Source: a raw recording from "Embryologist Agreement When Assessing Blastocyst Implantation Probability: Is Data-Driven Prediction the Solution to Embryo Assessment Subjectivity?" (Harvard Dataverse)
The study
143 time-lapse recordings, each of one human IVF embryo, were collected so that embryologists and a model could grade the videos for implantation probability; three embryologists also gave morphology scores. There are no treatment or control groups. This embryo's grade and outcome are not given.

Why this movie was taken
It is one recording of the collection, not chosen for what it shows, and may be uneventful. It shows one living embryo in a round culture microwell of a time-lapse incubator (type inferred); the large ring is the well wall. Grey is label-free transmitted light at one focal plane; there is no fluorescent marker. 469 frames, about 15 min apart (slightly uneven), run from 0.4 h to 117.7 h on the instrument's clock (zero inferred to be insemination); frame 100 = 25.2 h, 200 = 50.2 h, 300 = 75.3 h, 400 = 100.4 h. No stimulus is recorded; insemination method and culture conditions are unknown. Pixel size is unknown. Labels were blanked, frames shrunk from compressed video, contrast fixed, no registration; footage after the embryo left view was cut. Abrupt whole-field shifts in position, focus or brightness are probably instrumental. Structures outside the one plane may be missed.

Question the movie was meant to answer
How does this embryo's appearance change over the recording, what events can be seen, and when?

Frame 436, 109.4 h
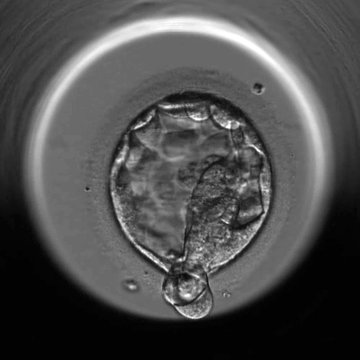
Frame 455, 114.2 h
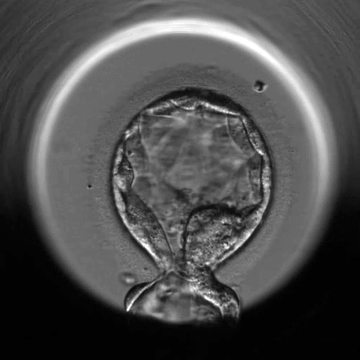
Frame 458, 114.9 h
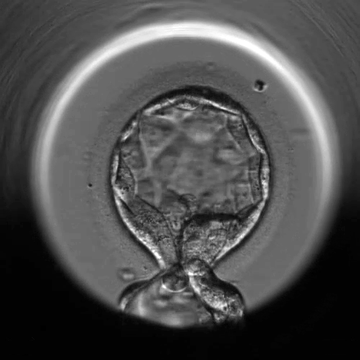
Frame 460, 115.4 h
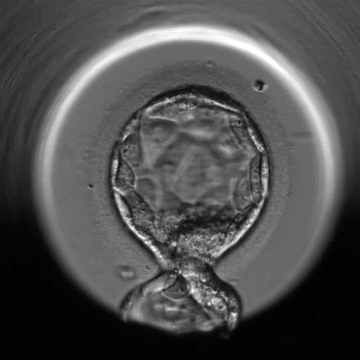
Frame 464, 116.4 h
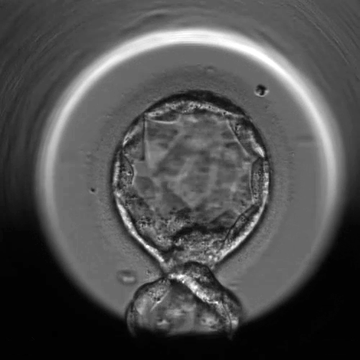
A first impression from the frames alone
The hernia deflates and refills twice while the main blastocoel stays open and nearly constant in width. Seen: the hernia cavity swells to 110.9 h, is lost by 111.7 h and refills by 112.7 h; it narrows again around 115.7-115.9 h, then refills. The main cavity does not collapse with it. Established: whole-blastocyst collapse and re-expansion is common. Inference: a neck packed with cells may act as a valve, so the two compartments can lose and regain fluid semi-independently, by local leak, local contraction or slow backflow. The main cavity is much larger, so a small exchanged volume would barely change its width; independence is not proven.

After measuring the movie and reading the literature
Hatching bulge deflates; main cavity stays open
In one human embryo squeezing out through a hole in its shell, the part outside clearly lost and regained fluid once, and probably a second time, while the part inside stayed open and narrowed by about 2% in the clear event; the same behaviour is already described in mouse embryos.

What cannot be tested comes first. One focal plane, 15 min steps and a dark lower field do not allow volumes, a leak or flow through the neck to be seen. Mechanism is therefore inference, and everything here is one embryo.

This embryo hatched as a figure of eight. A clear channel through its shell, the zona, appears between frames 276 and 277 (69.3 to 69.6 h), and the embryo later bulges out at that point. I infer laser assisted hatching; the record does not mention it.

The width of the bulge dips three times. One dip is a certain deflation: between frames 444 and 445 it falls from 86 to 59 px and reaches 99 px by frame 450, and the whole shrunken bulge is visible in the lit field. The dip at 461 is probable but partial. The embryo dropped 8 px in that step, which makes a fixed-row measure overstate the loss; with rows aligned to the embryo top, it is still about 15% narrower by eye. The dip at 451 is ambiguous.

The main part stays open throughout. At 445 it narrows by 1.65-1.90%, in 44-48 of 48 rows, against an SD of 0.23-0.38% for other steps. It therefore does not gain what the bulge loses, which speaks against backflow in that event. At 461 the change is weak (-0.45 to -1.24%, 24-30 of 48 rows), and at 451 absent. Other results also go against a simple shared pressure: fitted height is unchanged at 445, the step correlation is 0.27 without the two events, and the main part slowly narrows while the bulge grows. Communication of the two cavities is about even odds; a largely isolating neck remains possible.

Cropping by the lit field, frame shrinking and the single plane cannot explain 445, but could contribute to 451 and 461.

None of three other movies shows such a hernia in the frames viewed, so repetition is not testable; LNCG_640 shows an ordinary whole collapse for contrast.

The nearest known work, PMC5383253, names this 'outside collapse' in mouse: 64 of 74 figure-eight embryos, median two episodes, inside collapse in none; it proposes flow from inside to outside and notes human recordings that show it. Human figure-eight hatching with a trapped inner cell mass after small laser holes is also described. The source paper was not found in the open collection. What is left as new is one same-frame narrowing of the inside part.

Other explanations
(a) Semi-independent compartments with a valve-like neck (first reader): about 30%. For: no main change at 451, weak at 461, cells fill the neck. Against: clear narrowing at 445.
(b) Backflow from hernia into the main cavity: about 5% for 445. The main part should widen; it narrows. Not tested well for 451 and 461. Rough volumes at 445: main -0.11 million cubic px (fitted ellipsoid, bottom excluded, volume SD 1.0%), hernia -0.23 million if a sphere; same sign, not reliable as a budget.
(c) Tilt, movement or field edge: rejected for 445 (whole bulge visible, top moved 0 px). For 461 it contributes: the embryo dropped 8 px and fixed-row widths overstate the loss. About 30% that 461 is mainly reshaping. Conversely, the drop may follow deflation, if the growing hernia had been pushing the embryo up; order unknown at 15 min.
(d) Active contraction as trigger rather than a leak: about 30%, not distinguishable here.
(e) Focus, brightness or compression artefact: rejected for 445: background 108 in both frames, focus measure 150 to 165, like neighbours.

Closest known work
PMC5383253 (opened), nearest: mouse time-lapse. Defines 'outside collapse' in figure-eight hatching; seen in 64/74 (86.5%), median 2 per embryo (IQR 1-4), inside collapse in 0/74. Fig 8 caption describes the outside part expanded, collapsed and re-expanded, i.e. this phenomenon. Proposes flow from inside to outside and says earlier human recordings show the behaviour too. Same: outside collapse with the inside open. Different: mouse; no paired inside-width measurement in the passages read. Left as new: one same-frame narrowing of the inside part in one human embryo.
PMC5760060 (opened): human figure-eight blastocysts after a 25-30 micrometre laser hole on day 3, with trapped inner cell mass; no collapse of the outside part in the passages searched.
PMC10546075 (opened): review of whole-blastocyst collapse in human, pooled incidence 37.0%.
PMC6334947 (opened): human thawed blastocyst contractions; no outside compartment in the passages searched.
PMC4682972 (opened): mouse figure-eight hatching; no match for collapse.
PMC13025827 (not opened, abstract only): herniation after laser drilling.

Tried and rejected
My first reading, that the main part narrows at both large events at 4-7 SD, was withdrawn for 461 after a test over thresholds and rows. Fixed-centre radial size gave -4.3 to -4.8% into 461; rejected as confounded by the embryo's drop. Automatic neck detection, meant to measure the hernia relative to the neck, locked onto debris and the zona and was discarded; rows aligned to the embryo top were read by eye instead. A gap-tolerant hernia silhouette fragmented at higher thresholds; at the lowest threshold it gave 85 to 60 px into 445 and 123 to 99 px into 461. Particle registration returns near zero throughout and is weak evidence. The bottom-edge control in other movies followed the zona or halo. A first registration script failed on a library argument.

